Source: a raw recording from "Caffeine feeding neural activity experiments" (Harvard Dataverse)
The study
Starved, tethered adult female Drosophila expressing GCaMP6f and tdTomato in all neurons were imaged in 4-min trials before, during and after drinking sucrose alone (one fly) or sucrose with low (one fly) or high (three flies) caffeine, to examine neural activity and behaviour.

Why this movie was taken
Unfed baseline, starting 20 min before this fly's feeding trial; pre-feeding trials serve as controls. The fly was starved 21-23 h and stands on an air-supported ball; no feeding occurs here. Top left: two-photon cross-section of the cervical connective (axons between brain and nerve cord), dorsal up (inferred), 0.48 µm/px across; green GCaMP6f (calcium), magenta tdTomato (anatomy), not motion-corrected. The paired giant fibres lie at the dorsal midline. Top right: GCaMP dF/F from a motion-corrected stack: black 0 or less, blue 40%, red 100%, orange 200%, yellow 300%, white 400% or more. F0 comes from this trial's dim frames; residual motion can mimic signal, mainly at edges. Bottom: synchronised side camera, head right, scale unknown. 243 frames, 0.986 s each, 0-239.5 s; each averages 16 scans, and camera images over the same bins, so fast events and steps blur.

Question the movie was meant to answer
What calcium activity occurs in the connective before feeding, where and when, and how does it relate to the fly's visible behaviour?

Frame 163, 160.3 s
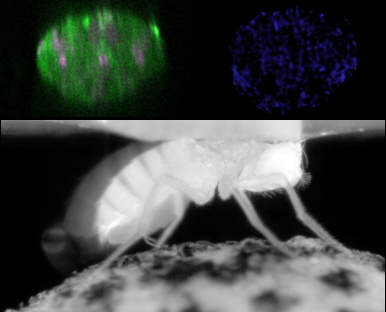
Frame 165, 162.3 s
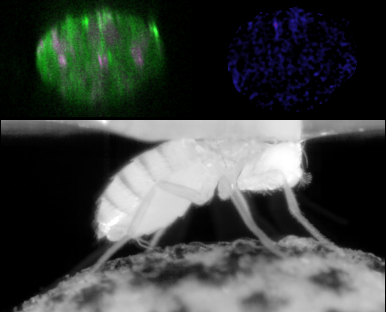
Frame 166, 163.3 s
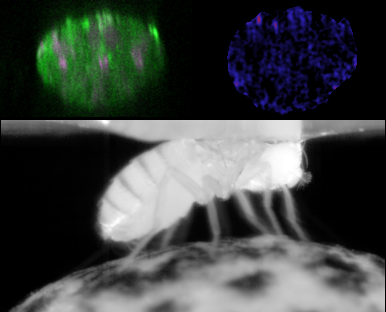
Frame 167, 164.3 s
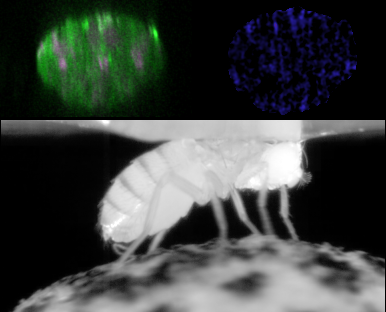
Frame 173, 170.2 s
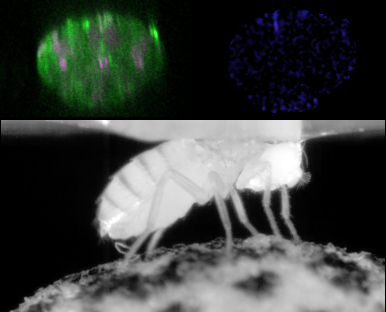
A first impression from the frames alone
A dorsal strand stays active for nearly 20 s after a two-second stepping bout. Seen: the strand reaches a core near 60-65% dF/F at 162.3-163.3 s, then holds about 50-65% while the rest of the section quiets and the legs stand still (170.2 s). It is still visible at 177.2 s, and is in the grain by about 185 s. tdTomato there rises by less than a tenth. Known: GCaMP6f decays within about a second. Inference: firing continues as a persistent state after movement, such as arousal or descending tone. The stance outlasts the signal, which argues against simple postural feedback.

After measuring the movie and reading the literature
One neck axon profile glows for twenty seconds
Once, in one unfed fruit fly, a single thin profile in the neck brightened as the abdomen stretched, stayed bright for about 20 s and then faded over about 10 s; what kept it bright is unknown.

What could not be tested comes first. The profile was not found in the same fly's later trial, its direction and identity are unknown, and the 16-Hz raw data were not available. The cause is therefore open.

What is seen is one event. In 1 of 3 movement episodes in this movie, and in 0 of 4 other movies opened, one thin dorsal profile brightened and stayed bright for about 20 s. It shows in the authors' dF/F panel and separately in the raw green image registered on tdTomato, as a second peak beside a bright neighbour. GCaMP/tdTomato rises from 3.37 to 4.35 and returns to 3.25. No other run of frames in the trial holds the fitted amplitude for more than one frame, and frames at the same tissue position are dim. Averaging 16 scans per frame cannot make a 20-frame plateau, but hides bursts; 3x3 binning could merge neighbouring axons; the sharp end in the dF/F panel may come partly from registration.

The first reader's timing and argument need correction. The rise comes with the abdomen extension at frame 162, before the main steps at 166-168. I first read a one-frame lead; the tdTomato-normalised trace does not secure it (z = 2.0). The fall is gradual, over about frames 180-192. The fly was not still: the ball crept nearly 12 px between frames 169 and 196, with small leg shifts. So an unchanged stance cannot be used against postural feedback.

Nor is posture shown. Strand and ball speed correlate at 0.75 in the decline, but both are slow trends; detrending gives -0.40, and outside the event there is no relation (0.01). Another ball creep, at frames 142-148, had no plateau. A persistent state, postural activity and slow calcium clearance all remain possible. Against the artefact account stands the ratio; against certainty stand a possible axial shift, dimming of the neighbour and noisy fits elsewhere.

In other flies, the sucrose candidate was flat after normalisation. Selected low-caffeine patches stayed 2-40% above their resting ratio 6-10 s after bouts, which makes lingering signal look less special.

The source text read reports only walking-related fluctuations before feeding. The nearest opened work is PMC9605690, with rest-encoding descending neurons near the giant fibres; related ideas are brake neurons and slow integration by ascending neurons. What remains new is a single description. It is worth following only by tracing this profile through the fly's other raw trials.

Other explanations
1. Persistent state or arousal after movement (the reader's reading), about 30%. For: plateau and fall after the main movement. Against: the argument that stance was unchanged fails; 2 of 3 movement episodes lacked the plateau; one profile only.
2. Posture or slow settling, ascending or descending, about 35%: evidence for and against above; the detrended test came out against a simple speed readout.
3. Slow calcium clearance or indicator saturation after a strong burst, about 15-20%: not testable here. Against: amplitude is flat for about 13 frames before it falls.
4. Motion, focus, registration or baseline artefact, about 5%. Against: ratio rises 29%; the bright neighbour's fitted position moves less than about 0.3 px between phases; the signal crosses a 2.3-px shift at frame 166; 17 position-matched frames have median amplitude 11.8 (max 24.9), against 57.7 on the plateau. For: axial movement of a GCaMP-only profile cannot be excluded; the bright neighbour dims from about 180 to 161-168 in the event, and amplitude has a weak correlation with lateral shift elsewhere (rho 0.23).
5. Ended by the proboscis movement at frames 186-187: unlikely, most of the fall came first. Integration of proboscis extensions: unlikely, no run at this level during the frame 101-126 train, though fits there are noisy.
The remainder is unspecified neural causes.

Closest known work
NEAREST: PMC9605690 (Aymanns 2022; passages opened). Same: two-photon cross-sections of the cervical connective; a few descending neurons encode rest, medially near the giant fibres, with speculation about tonic muscle tone. Differs: regression over many epochs and DN driver lines; no single plateau starting at an abdomen-extension episode in the passages read.
PMC11446846 (passages opened). Same idea: ascending brake neurons halt walking and raise leg-joint resistance. Differs: identified cells, activation, grooming context.
PMC10076225 (passages opened). Same: ascending neurons encode rest and walking, and PE-ANs integrate over >10 s. Differs: trigger is proboscis extension.
PMC4393157 (passages opened). Dopaminergic descending neurons follow leg movement rapidly; differs in timescale.
PMC6197219 (passages opened). Same preparation family; MDN/MAN activity with limb movements; no 20-s plateau in passages read.
PMC9411199 (source; passages opened). No such event in text read.
PMC7787663 (not opened; abstract): minutes-long persistent state in female brain neurons.
LEFT AS NEW: only the description of one 20-s plateau in one profile at one episode.

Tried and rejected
Onset before movement: weakened to 'same frame, or one frame earlier at most', because the ratio gives z = 2.0 at frame 161. Posture link: weakened, because detrending reverses the sign and there is no relation outside the event. Lateral shift of the neighbour and dF/F baseline as whole causes: rejected. Added temporal smoothing as cause: not supported in quiet frames 146-158, where successive pixel differences correlate at -0.505 (GCaMP) and -0.484 (tdTomato), as for independent frames; frames 213-222, with more tissue movement, gave -0.416 and -0.112 and are less clean. Sucrose-fly repeat: rejected on ratio. Literature searches for activity outlasting movement found no direct match.

